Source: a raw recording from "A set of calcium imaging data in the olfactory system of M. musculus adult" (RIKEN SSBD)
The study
In vivo two-photon GCaMP imaging of sensory neuron cell bodies, their axon terminals in olfactory bulb glomeruli, and mitral/tufted (M/T) cells. The collection was made to compare activity during nasal airflow (natural breathing, artificial sniffing or continuous flow) and during odors at several dilutions.

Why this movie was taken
It is trial 1 at airflow rate 200 (probably mL/min) in field posterior3, one of repeated trials at rates 200, 100 and 50. It films M/T cell dendrites in glomeruli of a living mouse; the GCaMP variant is not recorded. Both panels show the same 509 x 509 µm field (1.99 µm per pixel). Left: fluorescence in gray, fixed contrast, lightly smoothed. Right: dF/F against the mean of 0-9 s, blurred by 4 µm: black no change, red +30%, yellow +80%, white +150% or more, blue -25%, cyan -50%. 104 frames, 0.429 s apart, 0.0 to 44.2 s, 3-frame running mean. Airflow times are not recorded; onset near 13 s is only inferred from sampled trials of the series, and the end is unknown. No motion or bleaching correction, so tissue shifts can give false dF/F, and detector offset is not subtracted. Single sniffs cannot be resolved; fast flicker or banding may be aliasing.

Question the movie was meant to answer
Does M/T dendrite fluorescence change during nasal airflow at this rate, and if so when, where and in which direction?

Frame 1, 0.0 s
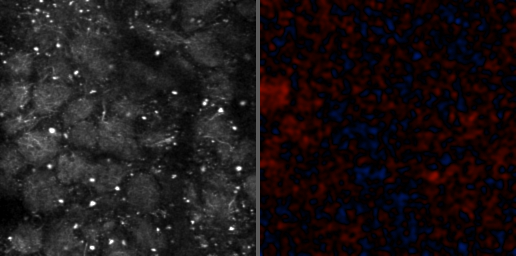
Mitral and tufted cells, the output neurons of the olfactory bulb, are at low, patchy resting activity. Their apical dendrites branch into tufts inside glomeruli, seen here as dozens of rounded, dim neuropil patches roughly 50-80 µm across, packed together with darker gaps that probably hold periglomerular cells and vessels. Finer strands in some patches are probably dendritic branches; the small, very bright spots could be labelled processes cut end-on or autofluorescent deposits, and their brightness alone does not indicate firing.

From other work, each glomerulus collects axons of sensory neurons expressing one odorant receptor. Their glutamate depolarizes the tufts, calcium enters and GCaMP brightens, while periglomerular and other interneurons can restrain the tufts. Sensory neurons also differ in mechanosensitivity, and airflow by itself drives sensory axons in about half of glomeruli in rodents (reviewed in PMC13116878). Airflow alone may therefore excite some glomeruli and, through inhibition or loss of resting input, quiet others. This trial tests that.

With airflow probably still off, most tufts sit near their own 0-9 s mean. One glomerulus at the field edge is about 10% above it and some neighbours are 3-4% up, while a central group is only about 2% below. The edge rise fills its glomerulus and may be breathing-linked or spontaneous input; the smaller offsets could be noise or slight tissue movement. No airflow response can be claimed yet.

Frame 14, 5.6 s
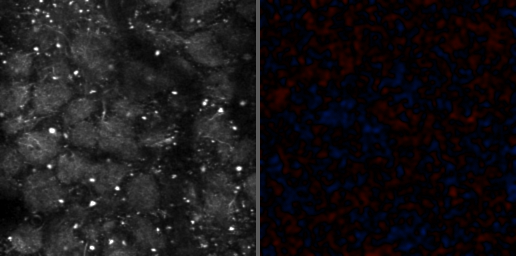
Before the inferred airflow onset, M/T tufts fluctuate glomerulus by glomerulus. By 0.9 s the large central glomerulus brightens by about 10-15%, while the one with prominent dendritic strands nearer the field edge dips by about 4%. By 1.7 s most of the central rise has gone, and by 2.6 s its tufts sit about 5% below their mean. The edge glomerulus that started high falls slightly below its mean by 3.9 s and is up about 6% again at 4.7 s; by 5.6 s nearly all are close to baseline.

Because these changes fill individual glomeruli and differ in sign between them, they look like local calcium activity rather than noise or whole-field movement. Tufts in one glomerulus share sensory input and are electrically coupled in other studies, so they would rise together. Breathing or spontaneous input is the probable drive. The dips could reflect interneuron inhibition or just a lull in firing. An airflow response must outlast or exceed these swings.

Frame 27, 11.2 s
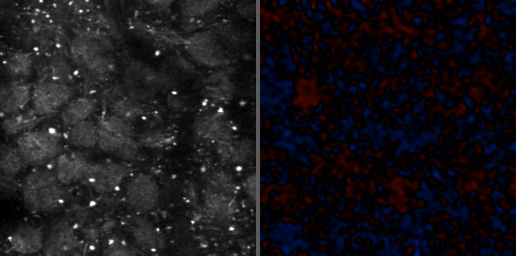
The tufts still show only brief, glomerulus-specific calcium swings and no sustained shift before the inferred airflow onset. The glomerulus with prominent dendritic strands falls about 8% below its mean at 7.3 s, is near it at 8.6 s, dips again by 6-9% at 9.4-10.3 s, and has mostly recovered by 11.2 s. The first dip comes with similar lows of 3-6% in neighbours on that side of the field, so slight movement or shared input could contribute. The second is deepest in this glomerulus, favouring a local fall in calcium. A glomerulus in one corner of the field also dips, by about 6%, at 8.6 s.

Such dips imply that these tufts carry appreciable resting calcium activity, which probably drops when sensory drive lapses or interneurons inhibit them. Elsewhere, the large central glomerulus is slightly raised at 7.3 s, and by 11.2 s another glomerulus brightens by about 5% while its edge neighbour is slightly low, so adjacent glomeruli are not in step. Breathing sampled too slowly could also beat into apparent slow swings.

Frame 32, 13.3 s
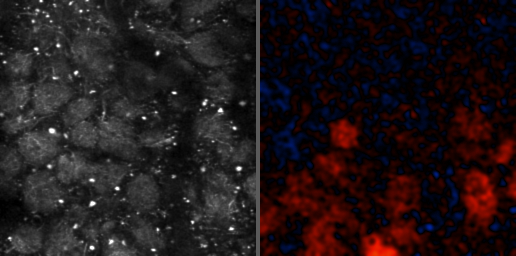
Many glomeruli now receive excitatory drive almost together, and their M/T tufts take up calcium: at 12.9 s the field is near baseline, and by 13.3 s about ten glomeruli, nearly all in one half, have risen roughly 10-27%. This breadth and synchrony exceed the earlier one-at-a-time swings and match the inferred airflow onset, so it is probably the start of the airflow response, though one frame cannot show that it lasts. The running mean blurs onset by about a frame and probably understates the first rise.

The rises fill glomeruli and spare some gaps, and the bright spots hold position to within about 0.2 µm, arguing against movement. A small glomerulus brightens by 17% while the large central one beside it does not change, as expected if their receptor-specific inputs differ in sensitivity to airflow. The opposite half stays quiet. The strand-bearing glomerulus is slightly low, but was already so by 12.4-12.9 s, so airflow-driven inhibition is not shown there. A corner glomerulus, up about 6% at 12.4-12.9 s in one of its swings, is back at baseline just as the tissue around it brightens, so it alone in this half fails to gain.

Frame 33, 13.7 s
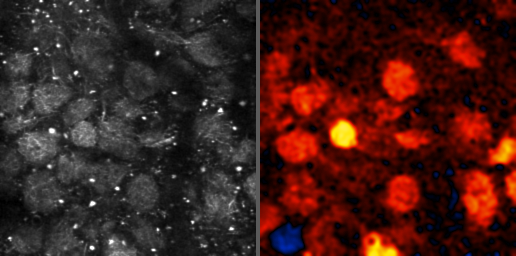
The airflow response now recruits M/T tufts across most of the field, and different glomeruli take up very different amounts of calcium. The small glomerulus that led climbs from about 17% to roughly 90% above its mean. Several glomeruli in the previously quiet half jump to about 20-36%, and the strand-bearing one reverses from slightly low to about 33% up. The large central neighbour gains only about 16%, supporting receptor-specific differences in drive or gain.

The corner glomerulus that failed to rise does the opposite, going from near baseline to roughly 12% below its mean. The drop fills that glomerulus with a sharp border while bright spots hold position, so its tufts are probably losing ongoing activity. Interneurons recruited by neighbours could inhibit it, or its own sensory input could fall; persistence is untested.

The one-half-first pattern need not be a biological delay: a scan line crossing the field at airflow onset could produce it, and that is the likelier reading. The faint rise between glomeruli may be out-of-focus neuropil.

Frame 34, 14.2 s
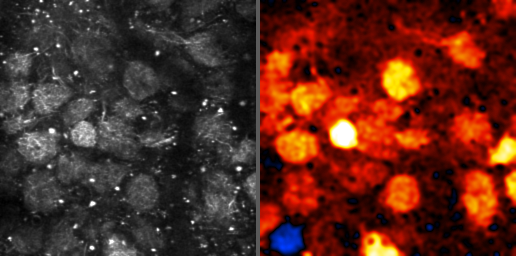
The airflow response is still building: M/T tufts in most glomeruli take up more calcium, but to very unequal levels. The small leading glomerulus climbs from about 90% past 150% above its mean, the display ceiling, while several others go from about 30-36% to 50-80%. A few weakly driven ones near the corner glomerulus, at 10-15%, barely gain, so drive or calcium entry is probably already levelling off there. The three-frame averaging could stretch an abrupt onset into this ramp.

The large central glomerulus now rises to roughly 40%, so its earlier small gain meant a weaker or later response, not that airflow spared it. A second glomerulus, on the far side of the field from the strand-bearing one, reaches about 40%, and the long, thin process that runs into it brightens too, probably a dendrite carrying activity beyond the tuft.

The suppressed corner glomerulus deepens from about 12% to 19% below its mean, with the same sharp border. This persistence as its neighbours rise fits lateral inhibition, but reduced sensory input remains possible.

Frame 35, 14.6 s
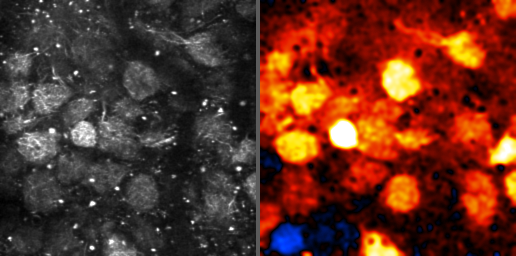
The airflow response is diverging: the more strongly driven M/T tufts keep accumulating calcium while some weaker ones give it back. The strand-bearing glomerulus climbs from roughly 60% to 80% above its mean, the separate one with the long process from 40% to 67% as that process brightens further, and another strong glomerulus passes 115%. The large central one reaches about 55%. The small leader is over the display ceiling, but its raw fluorescence is still climbing, to a level equivalent to roughly 220%.

Near the suppressed corner glomerulus, now about 22% down, the adjoining glomerulus reverses from about 13% above its mean to slightly below it, and the next slackens from about 26% to 21%. Interneuron inhibition building behind the initial excitation could sharpen such contrast, and would fit suppression spreading to neighbours. However, the losses cluster in the same part of the field that rose first, so a passing phase of drive, caught by the scan, could also explain them. The new dip is shallow and needs to persist.

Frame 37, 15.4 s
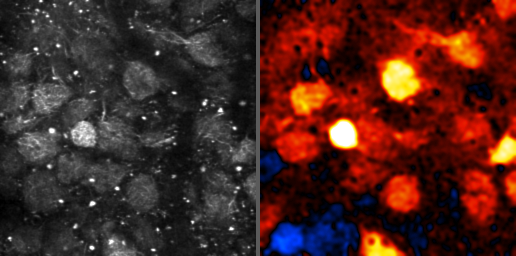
The initial airflow response is now relaxing into a more selective one: M/T tufts in most glomeruli lose calcium, while a few hold much of theirs. The small leader is still over the display ceiling, though its raw fluorescence has begun to fall, by roughly a tenth, and another strong glomerulus eases only from about 117% to 105%. By contrast, the strand-bearing glomerulus drops from roughly 80% to 30%, while a neighbour that started nearly as high keeps over 50%. Response size therefore does not alone set the decay. The process-bearing glomerulus fades from about 67% to 50% while its process barely changes, and the large central one falls from about 55% to 28%.

Sensory adaptation, synaptic depression or growing inhibition could each truncate the drive, with GCaMP's own decay setting part of the speed. A passing breathing phase remains possible, but losses now reach both halves, which a regional scan effect would not explain.

The dip beside the suppressed corner glomerulus deepens to roughly 10% below its mean, and a glomerulus cut by the field edge also goes about 8% low. This persistent suppression strengthens the case for inhibition, though reduced sensory input would look the same.

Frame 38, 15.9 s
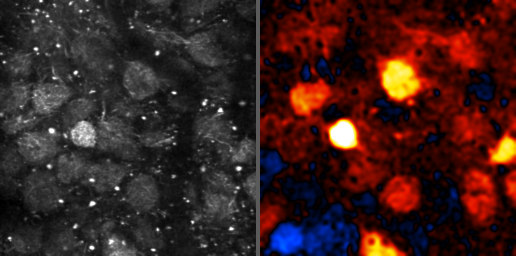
The airflow response keeps narrowing: M/T tufts in many weakly driven glomeruli lose most of their extra calcium, while a few glomeruli sustain theirs. The large central glomerulus falls from about 28% to 12% above its mean, the strand-bearing one from about 31% to 10%, and the process-bearing one from roughly 50% to 25%, with its process fading too. The strong glomerulus nearby loses less in proportion, to about 90%. The small leader remains over the display ceiling; its raw fluorescence is high but falling.

One modest responder barely declines, staying near 23-25%, while another that began higher drops from about 39% to 27%, so calcium clearance or GCaMP decay alone cannot set who fades. Sensory drive probably persists in some glomeruli and adapts, or is overridden by inhibition, in others.

The suppressed corner glomerulus holds at about 24% below its mean and its neighbour near 11%. The next large glomerulus, which led the early decline, now slips just below baseline. Suppression may be spreading, but this dip is shallow, and fading out-of-focus neuropil could add to it and to the new lows between glomeruli.

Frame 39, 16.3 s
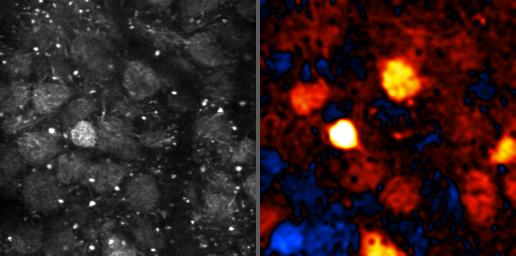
The airflow response keeps narrowing, now in its strongest members too. The process-bearing glomerulus falls again, from about 25% to 13% above its mean, and its process fades with it, so dendrite and tuft are losing calcium together. The strong glomerulus nearby slips from about 90% to 77%. The small leader stays over the display ceiling, but its raw fluorescence has fallen by about a fifth from its peak. Both remain far above the others, so their M/T tufts probably still receive sensory drive, although slow GCaMP decay from a high peak could prolong the signal.

The two modest responders part further, one holding near 22% as the other eases to about 19%, so some drive is sustained and some is simply slower to fade.

The suppressed corner glomerulus and its neighbour hold their levels, while the next large one stays slightly below baseline over more of its area. An edge glomerulus that had peaked above 60% is now about 8% low, a clear reversal. A small glomerulus beside the leader also dips just below its mean. That would fit local inhibition around an active glomerulus, but this dip is shallow, and other new lows lie in gaps, where fading out-of-focus neuropil or noise could produce them.

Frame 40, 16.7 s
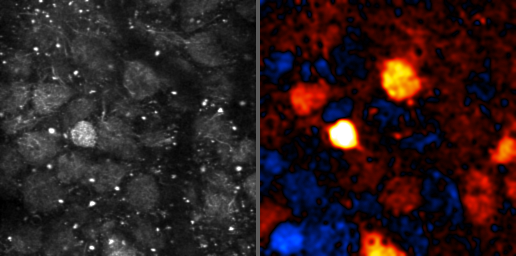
The dip beside the small leader now looks like a real, if weak, suppression of that neighbour's M/T tufts. It deepens to roughly 7% below its mean, beyond the usual 1-3% baseline scatter of a glomerulus, and fills most of the small glomerulus, which had been almost 50% up only two seconds earlier. Light spilling from the bright leader would hide a dip, not create one. Local inhibition by interneurons recruited by active glomeruli is possible, but a loss of its own sensory input would look the same; in odor studies, suppressed M/T glomeruli nearly always lose glutamate input too (PMC8059884).

Elsewhere calcium keeps draining from other responders: one modest responder fades from about 19% to 14%, and a stronger one at the field edge from roughly 70% to 54%. The strong glomerulus slips to about 71%, and a moderate responder near the leader from 32% to 27%. The leader is still clipped, but its raw fluorescence has lost about a quarter of its peak rise, so it too is declining. The corner glomerulus stays suppressed by about 24%.

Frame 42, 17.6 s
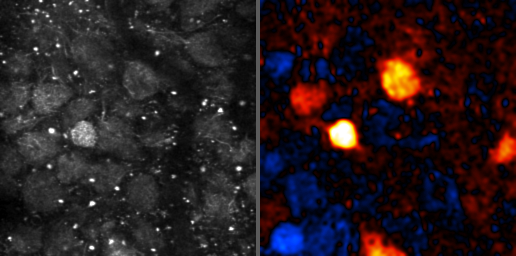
M/T tufts in the weaker glomeruli have now nearly lost their airflow-evoked calcium, leaving a handful of active ones. Two modest responders on the side of the field away from the leader fade steadily, one from about 14% to 4% above its mean and the other from roughly 19% to 7%. Their drive was therefore transient, whereas the moderate responder near the leader, which stood only slightly higher, eases just from about 27% to 23%. This again points to glomerulus-specific adaptation or inhibition rather than GCaMP decay alone.

The small leader drops below the display ceiling in patches, as its tufts go on losing the calcium they gained at onset. The strong glomerulus eases only slightly, to about 68%.

The dip beside the leader persists at roughly 4-6% below its mean; its small easing is within the ordinary swings of a resting glomerulus, so it neither supports nor rules out steady inhibition from that neighbour. An edge glomerulus is now about 13% low and the corner one about 24%, so suppression is deeper and more durable elsewhere.

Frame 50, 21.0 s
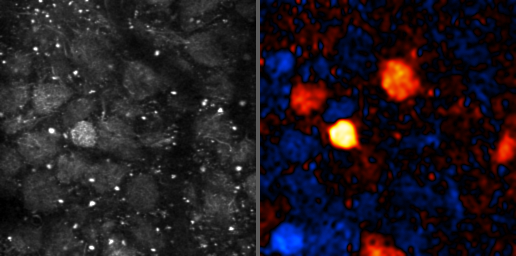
M/T tufts in the strongest glomeruli are losing calcium slowly, while a small set stays active. The small leader has dropped below the display ceiling, to roughly 120% above its mean. The strong glomerulus falls from about 68% to 45% by 19.3 s, then levels off, while the moderate responder holds about 23%. This levelling favours continued drive over leftover GCaMP signal, probably adapting sensory input that interneuron inhibition partly offsets. Whether airflow is still on is unknown.

The dip beside the leader persists and deepens slightly, to about 7% below its mean at 18.9 s and 10% by 21.0 s. Weak local inhibition is plausible, but it does not ease as the leader declines, and lost sensory input would fit as well. The corner glomerulus stays about 25% down and an edge glomerulus about 15%. The strand-bearing glomerulus, once 80% up, is now drifting below its mean.

A glomerulus across the field rises to roughly 14% at 18.9-19.3 s and fades by 20.6 s, either a swing like those before airflow or fluctuating drive. Other lows are broad and shallow; bleaching could contribute.

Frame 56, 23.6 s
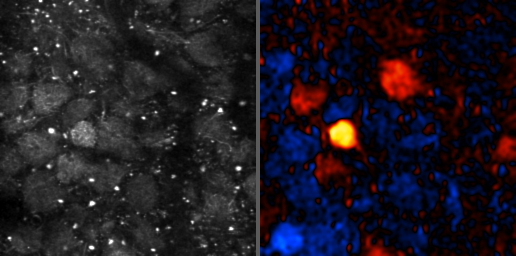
M/T tufts in the persistently active glomeruli lose more calcium, and at the end of this stretch they begin to do so together. The leader eases only from roughly 123% to 107% by 23.2 s, then steps down to about 89% at 23.6 s. Two edge glomeruli, about 28% and 23% up at 23.2 s, fall to 20% and 12% in the same frame. The strong glomerulus falls earlier, from about 47% to 31% by 21.9 s, and then holds near 30%, while the moderate responder slips from about 23% to 15%. Slow, uneven loss until 23.2 s fits weakening, fluctuating sensory drive; the shared step may be its withdrawal, though one frame is little to go on.

A large glomerulus on the far side of the field from the leader rises to about 12% at 21.9-22.7 s and is back at baseline by 23.6 s, resembling the earlier swings. One adjoining the leader starts to rise just as the others step down, from 2% to 10% between 22.7 and 23.6 s, so it may be linked to the same change.

The corner glomerulus remains about 25% down, even as its active neighbours weaken. Its suppression therefore does not closely track their activity; sustained interneuron inhibition or reduced sensory input could maintain it.

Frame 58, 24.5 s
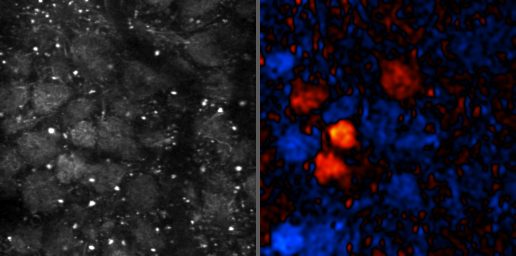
Several airflow-driven glomeruli now lose drive abruptly and nearly together. The leader's M/T tufts go from about 89% to 68% above their mean by 24.0 s, then to roughly 41% by 24.5 s, a far faster fall than their slow decline over the preceding seconds. The strong glomerulus drops from about 30% to 14%, and two edge glomeruli return from 12-20% to baseline. This synchrony suggests that shared sensory input has fallen, probably because airflow stopped; the same abrupt fall comes at this time in the other three trials at this rate, so a chance breathing lull is unlikely. The moderate responder still holds about 13%. The earlier slow decay was therefore not the limit of GCaMP's kinetics, supporting continued drive until now.

The glomerulus adjoining the leader does the opposite, climbing from about 10% to 23% and brightening in raw fluorescence. It could be an offset response or release from inhibition, since its rise and the leader's fall run side by side. The strand-bearing glomerulus slips to about 13% below its mean, and the corner glomerulus remains 24% down, with no rebound yet.

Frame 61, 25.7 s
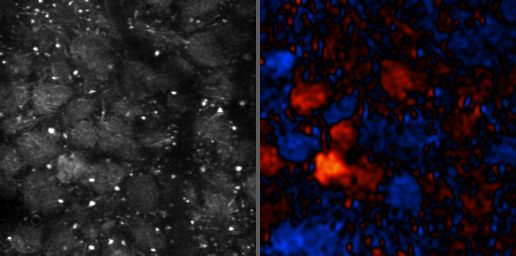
The airflow-driven set continues to lose calcium while a different set of M/T tufts gains it. The leader falls from roughly 41% to 15% above its mean in about 1.3 s. This may be little more than calcium clearance and GCaMP decay after its drive has collapsed. The strong glomerulus is steady near 12-14%, and the moderate responder gains slightly, to 16%, so not all input has stopped.

The glomerulus adjoining the leader climbs from about 23% to 35%, mostly by 25.3 s, then levels off. Its other neighbour rises from near baseline to about 10%, and a previously low glomerulus cut by the field edge to about 16%. This opposite timing strengthens the case for an airflow-offset response. Release from the leader's inhibition is less likely: in trials at lower airflow rates the leader fades seconds earlier, yet the adjoining glomerulus still rises at this time.

The corner glomerulus eases from about 24% to 15% below its mean, its first clear recovery. If that continues, its suppression probably depended on airflow, through inhibition or reduced sensory input.

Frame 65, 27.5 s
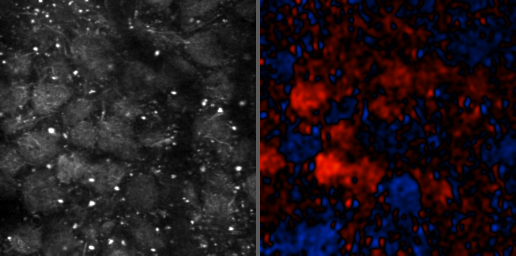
With much of the airflow-evoked activity gone, the field is drifting back toward its pre-airflow state. The late riser beside the leader loses calcium steadily, from about 35% to 24% above its mean, so its burst was transient. That fits an offset or rebound response better than lasting drive, though a brief breathing-linked input would look the same. Its other neighbour stays near 10-12%, so the two tufts still behave independently.

The strong glomerulus stays roughly 11% up, while the moderate responder gains slightly, to about 18%. Some input therefore persists or has returned.

Suppression is lifting, in several glomeruli almost together. The corner glomerulus recovers from about 15% to 6% below its mean, while the low patch that remains beside it is its neighbour, still about 10% down. Another low glomerulus at the field edge goes from 16% to 5% down, and the small dip beside the leader from 8% to 4%. This shared timing across separate glomeruli fits withdrawal of a common airflow-linked influence better than release from any one active neighbour; recovering sensory input or fading interneuron activity could both do it.

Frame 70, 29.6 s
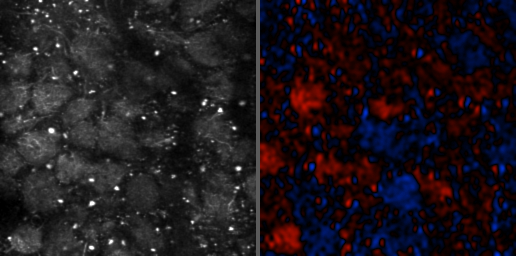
The last airflow-evoked calcium is draining away, while new, glomerulus-specific swings replace it. The leader's M/T tufts fall from about 12% to 5% above their mean and the late riser beside it from 24% to 8%, confirming a transient burst. The small suppressed neighbour returns to baseline by about 28.3 s, as recovering sensory input or fading inhibition would both predict.

The corner glomerulus, suppressed since airflow onset, reverses from roughly 6% below its mean to about 16% above, mostly between 28.3 and 29.2 s, and brightens in raw fluorescence. Its neighbour also becomes less depressed, from 10% to 6% down. Rebound after release from inhibition is possible, but so is fresh breathing-linked or spontaneous drive; the same glomerulus also overshoots after its suppression in the other three trials at this rate, so it is probably a regular aftermath of airflow.

The large central glomerulus slides to about 7% below its mean as a smaller neighbour reaches about 10%, resembling its pre-airflow fluctuations. Another sharply bordered low glomerulus, a transient responder at onset, stays roughly 8% down, so suppression does not end everywhere at once.

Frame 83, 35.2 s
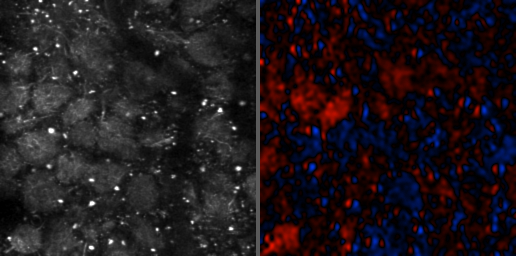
M/T tufts have largely gone back to pre-airflow behaviour, with local calcium swings around a nearly settled baseline. The strand-bearing glomerulus dips slightly at 31.3 s, is about 4% above its mean at 32.6 s, falls to about 9% below it at 33.5 s and has mostly recovered by 35.2 s. This resembles its dips before airflow, so brief lows here do not require airflow-driven suppression. At 32.6 s the moderate responder rises from about 7% to 17% and the large central glomerulus regains its mean, so some of these swings may share breathing-linked input, though sparse sampling prevents matching them to breaths.

Between 34.3 and 35.2 s, the leader's small neighbour, suppressed during the airflow response, jumps from near baseline to roughly 17% above its mean, brightening in raw fluorescence. New spontaneous or breathing-linked drive is likeliest this late.

The corner glomerulus that reversed stays about 11-21% up for over 5 s. That is long for a simple rebound, so renewed input is plausible, perhaps on top of an after-effect of airflow. The sharply bordered low glomerulus eases to only about 3% down.

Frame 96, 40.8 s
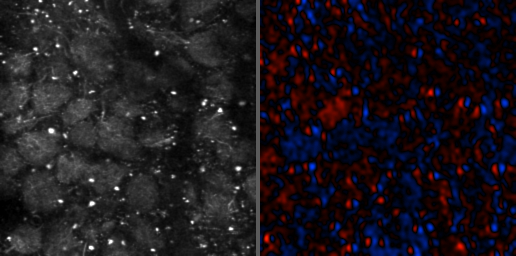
M/T tufts continue to swing independently around a nearly restored baseline, with no sign of a second field-wide response. The leader's small neighbour peaks near 21% above its mean at 35.6-36.0 s, falls to about 6% by 36.9 s, is at baseline at 39.1 s and has regained roughly 11% by 40.8 s. The corner glomerulus that reversed loses its calcium signal by 37.8 s, regains about 10% by 39.1-39.9 s and is at baseline again at 40.8 s, so its renewed input now looks intermittent. The two are out of step, one low at 39.1 s while the other is up, so they probably receive separate spontaneous or breathing-linked drive, though sparse sampling could distort the timing.

The strand-bearing glomerulus repeats its familiar dip, to about 9% below its mean at 39.1 s, and only partly recovers. The sharply bordered low glomerulus is now within 2% of its mean, so its long suppression has lifted. Two responders at the field edge stay about 5% down, perhaps from lingering inhibition, reduced input or bleaching.

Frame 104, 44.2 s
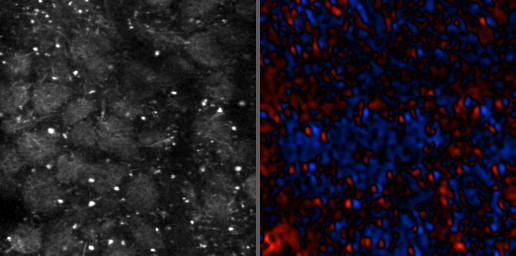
The M/T tufts end the trial swinging glomerulus by glomerulus, with no second field-wide response. The leader's small neighbour peaks near 13% above its mean at 41.2 s, weakens, partly recovers by 42.9 s and is near baseline at 44.2 s. Its neighbour toward the field edge reaches about 9% at 41.6-42.5 s, then fades. The corner glomerulus that reversed earlier rises again, to about 10% by 43.8-44.2 s, supporting intermittent spontaneous or breathing-linked drive.

The strand-bearing glomerulus briefly regains its mean at 42.1 s, then dips about 7%. By 44.2 s the large central glomerulus and surrounding tissue are also roughly 6% low. This low crosses glomerular borders, so bleaching or slight drift, which has carried the tissue about 1.5 µm sideways by now, could explain it as well as reduced drive.

Overall, the trial shows a widespread, unequal calcium rise near the inferred airflow onset, selective persistence for about 10 s, suppression in several glomeruli over the same period, and a late rise in others as the persistent set collapses. Whether inhibition or lost sensory input caused the suppression remains unresolved.

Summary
Mitral and tufted (M/T) cells receive sensory-axon glutamate in glomeruli, and GCaMP reports calcium in their dendritic tufts. Before about 12.9 s, tufts swung briefly by 5-15%, largely glomerulus by glomerulus. At 13.3-14.6 s most glomeruli took up calcium nearly together but very unequally: the small leader passed 150% above its mean, while the large central one reached only about 55%. One corner glomerulus fell, reaching about 24% below its mean by 15.4 s.

From 15.4 s the response narrowed. Many tufts returned to baseline or below, while a few stayed raised for about 10 s, probably by continued but weakening drive. At 23.6-24.5 s the leader and other active glomeruli fell abruptly, probably as shared input dropped, and a neighbour of the leader rose to about 35% by 25.7 s. Suppression then lifted: the corner glomerulus was only 6% down at 27.5 s and about 16% above its mean by 29.2 s. Local swings resumed until 44.2 s.

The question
Largely answered. Tuft fluorescence clearly changes near the inferred onset, in both directions. Most glomeruli rise between 13.3 and 14.6 s, the corner one falls, and a few rises last until about 24 s; the frames at 0.0, 14.2, 16.7 and 25.7 s show this. The changes fill glomeruli while bright spots move less than half a pixel through the main response, so movement is a poor explanation. Three more trials at this rate repeat onset, collapse, corner suppression and late rise at the same times, so an external, timed stimulus drives them; that it is airflow is still inferred, because its timing is unrecorded. Single trials at 100 and 50 share the onset, but the leader and several others fade sooner, so this rate seems to prolong the response. Percentages are glomerular means: uncorrected offset biases dF/F, dim baselines can inflate it, and bleaching or drift may deepen late lows.

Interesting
1. Several glomeruli reverse sign: the leader's small neighbour and an edge glomerulus are raised at 14.2 s but low at 16.7 and 25.7 s. Delayed interneuron inhibition could follow excitation. The reversal is well supported, the mechanism is not. At rates 100 and 50 the leader fades early, yet its neighbour stays low until about 24 s, so inhibition from the leader alone is unlikely; for odors, M/T suppression usually accompanies reduced glutamate (PMC8059884). Imaging sensory terminals alongside tufts, with GABA receptors blocked, would separate inhibition from lost input.

2. A glomerulus adjoining the leader responds weakly at 14.2 s but strongly at 25.7 s, as the leader collapses. It probably signals airflow offset: it rises near 24 s in all six trials compared, even those where the leader had already faded, which argues against escape from the leader's inhibition. Confidence is moderate, since airflow times are unrecorded. Varying airflow duration, with timing recorded, should shift a true offset response.

3. The corner glomerulus is suppressed for over 10 s, then raised intermittently. Airflow may silence ongoing input that later returns, or inhibition may lift. Both phases recur in the other trials at this rate, so the sequence is well supported; its cause is not. Recording breathing, and scrubbing the airflow of odor, would test whether airflow itself drives it.

